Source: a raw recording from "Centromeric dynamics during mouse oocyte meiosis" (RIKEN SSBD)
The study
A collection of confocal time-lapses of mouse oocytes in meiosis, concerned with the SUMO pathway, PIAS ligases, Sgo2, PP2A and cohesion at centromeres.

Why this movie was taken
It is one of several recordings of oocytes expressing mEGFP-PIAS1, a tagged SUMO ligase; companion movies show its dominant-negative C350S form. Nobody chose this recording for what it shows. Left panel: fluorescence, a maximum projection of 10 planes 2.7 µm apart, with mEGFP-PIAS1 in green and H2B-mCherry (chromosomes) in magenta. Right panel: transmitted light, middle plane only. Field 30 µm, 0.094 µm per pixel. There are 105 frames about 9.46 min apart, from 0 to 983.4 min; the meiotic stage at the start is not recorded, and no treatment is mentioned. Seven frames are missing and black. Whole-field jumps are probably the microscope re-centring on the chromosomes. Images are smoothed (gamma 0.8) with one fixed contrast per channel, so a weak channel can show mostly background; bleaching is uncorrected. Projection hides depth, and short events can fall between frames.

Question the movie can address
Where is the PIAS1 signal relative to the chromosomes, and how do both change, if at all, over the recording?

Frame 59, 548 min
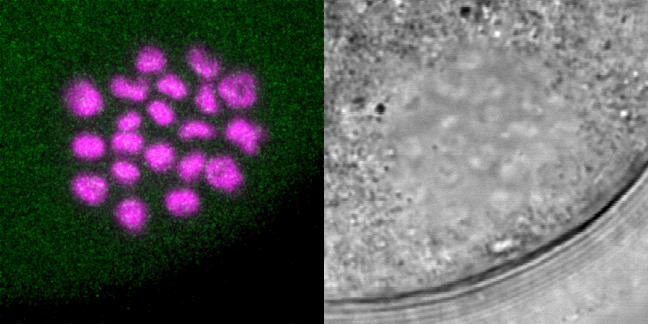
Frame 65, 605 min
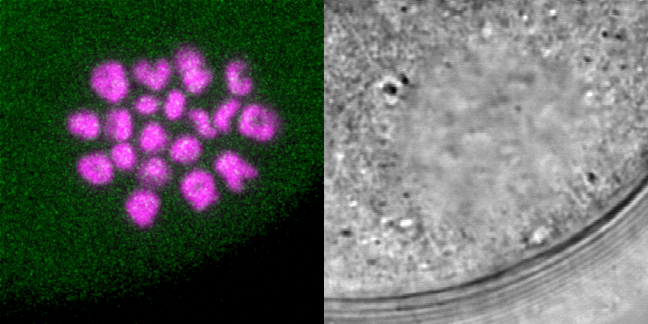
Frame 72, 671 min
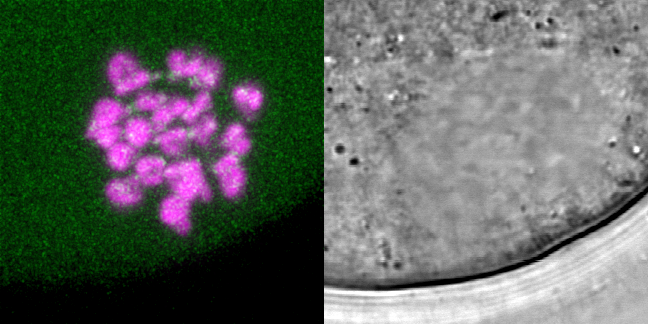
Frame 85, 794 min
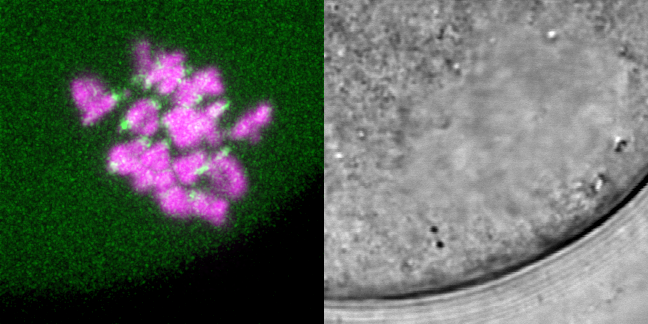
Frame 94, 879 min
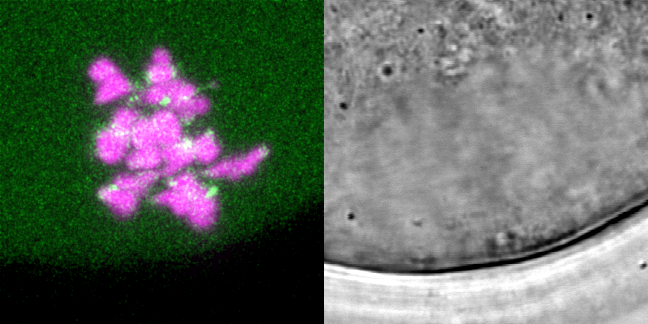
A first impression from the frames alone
MEGFP-PIAS1 switches from an even bivalent coating to discrete foci late in a prolonged metaphase I. Seen: a lone marginal focus at 643 min, many patches by 671 min, and clear foci at 700-756 min. By the notes' measurements, cytoplasmic mEGFP-PIAS1 rises only about 10% while the foci form, and H2B-mCherry stays level. No homologues visibly separate, so the foci do not need anaphase. Inference: slow filling of the oocyte with tagged protein does not easily explain this onset, about 10 h after breakdown. A concentration threshold, timed appearance of SUMO substrates at pericentromeres or kinetochores, or condensate or aggregate formation would fit. The onset differs between companion oocytes cited in the notes, and this could separate a dose effect from a timing effect.

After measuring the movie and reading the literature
Tagged SUMO ligase forms spots without visible anaphase
In two of four mouse eggs filmed with an added fluorescent SUMO ligase (PIAS1), whose paired chromosomes did not visibly separate, the protein went within one to two hours from a faint coat on the chromosomes to bright spots; in the other two, clear spots were seen only after the chromosomes divided.

What is not tested comes first: no centromere marker, SUMO stain, dose series, level-matched mutant or unprojected stack exists here, so centromere identity and mechanism are inferences.

What is seen: late in metaphase I, mEGFP-PIAS1 in this oocyte goes from a faint chromatin coat to foci. Strong foci number 0-3 up to frame 70, 12 at frame 71 and 33 by frame 79, and green decouples from H2B (correlation 0.7 to 0.33). Cytoplasm rises only 8% over frames 69-75. The coat had grown for hours, however, and much of the change is greater overall enrichment with foci on top; p99 relative to the median chromosome signal rises only from about 3 to 4.8. 'Steepening over one to two hours' fits better than 'switch'. Chromosomal excess scales as cytoplasm^1.4 before and ^5 after onset.

Two of four wild-type oocytes show this without visible segregation. L1 does so at about 480 min, with 39 foci on about 20 bivalents, as centromeres would give; L7 reaches 33. The other two, L4 and L17, divide and show clear foci plus a midzone band afterwards. Neither of two C350S oocytes forms foci, but their brightness proxy is lower, so this does not show that catalysis is needed.

Could processing produce it? A maximum projection cannot create bright localised foci, but it can hide weak ones under the noise of ten planes, and subtracted background can too; both could exaggerate the steepness. It also hides small homologue separations along the viewing axis. Plate tilt coincides with onset in L7; in L1 foci start before most of the tilt. Contrast is fixed within a movie, but not between movies.

What sets the onset is open. A noise-based level proxy is similar at onset in L7 and L1 (about 69-76 and 68-71) although they differ by three hours, suggesting level rather than clock. Against it: two oocytes only, a second proxy agreeing less well, post-anaphase foci at lower values (40-52) in L4 and L17, and fewer L4 spots later at higher values. Cell-cycle state must matter too, and an anaphase-like transition without separation remains possible. Whether PIAS1 excess blocks division cannot be told.

The likely source, Ding et al. 2018, was not readable. The nearest paper opened, PMC12436617, cites it for SUMO and PIAS maintaining pericentromeric cohesin after anaphase I. What may be new is the focus onset on unseparated bivalents, which that paper could already contain. The observation is confirmed. The interpretation is partly supported: a non-linear onset is seen, while threshold, substrate timing and condensation are not distinguished.

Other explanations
Rivals overlap, so the figures need not sum to 100%.

1. Concentration threshold or condensate of overexpressed PIAS1 sets the metaphase I onset, about 35%. For: cytoplasmic SNR squared, a crude photon proxy, is 69-76 in L7 (frames 69-75) and 68-71 in L1 (frames 50-52), though onsets are about 180 min apart. Against: n=2; the other proxy (c/slope) gives 90-98 against 97-102; L4 and L17 formed foci at 40-52 after anaphase; L4 had fewer spots at 64-70 in meiosis II.

2. Anaphase-like biochemical transition without homologue separation, about 25%. For: L1's onset (about 480 min) is near the time L4 (about 490) and L17 (about 455) divide. Against: no midzone band, bivalents look intact, L7 is about 3 h later. No cyclin B or securin reporter, so untested.

3. Fixed hours since breakdown, about 10%. Against: two onsets about 3 h apart.

4. Tilt, depth or focus, less than 5%. In L7 tilt and onset coincide, so L7 alone does not exclude it. In L1 foci begin at frames 51-54, before most of the tilt.

5. Bleed-through, display scaling or saturation, less than 2%. Contrast is fixed within a movie and green departs from the H2B pattern. L1's H2B is saturated over 1,666-3,585 px, which weakens its correlation test.

6. Sick oocyte or aggregation, about 10%. L17's polar body later makes huge green blobs and late L7 chromosomes are disordered. Against: foci precede disorder in L7 and L1.

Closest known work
Nearest opened: PMC12436617 (passages read). It cites Ding 2018 that SUMO/PIAS maintains pericentromeric cohesin after anaphase I. Same: PIAS, pericentromere, oocyte. Differs: the passages give no PIAS1 localisation time course. Left as possibly new: foci on unseparated bivalents in 2 of 4 oocytes, with a steep onset.
PMC9194678 (passages read): SUMO at pericentromeric heterochromatin of maturing prophase oocytes. Differs: not PIAS1, no late metaphase I onset.
PMC11496499 (passages read): Aurora-B colocalises with SUMO-2/3 in mouse oocytes. Differs: no PIAS1 time course.
PMC5222697, PMC6138424 (abstracts only): C. elegans PIAS/SUMO ring complexes on bivalents before anaphase. Differs: mid-bivalent ring, worm.
PMC5856775, PMC5884673 (abstracts only): APC4 SUMOylation promotes anaphase in human cells; a lead only.
PMC8629431 (passages read): nothing on SUMO in the returned passages.
PMC3322457 could not be opened.

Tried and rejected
Tilt as sole cause: rejected on L1's order of events, not on L7. Focus gain: sharpness falls. Bleed-through: correlation falls in L7. Noise: cytoplasm almost empty of spots. Proportional filling: log-slope 5-8, though projection can steepen this. Raw green across movies: invalid, replaced by a noise proxy that is only suggestive. Positive control: the 6-SD detector finds post-anaphase foci in L4 (41 at frame 64, against 0-4 at frames 48-54) but separates poorly in L17 (34 at frame 60, against 15-18 before). The 10-SD count was not run in L4, L17 or C350S. L1 6-SD spots were already 41 at frame 50, when 10-SD foci were 4. dn L19 and L27 not opened (limit of 5).

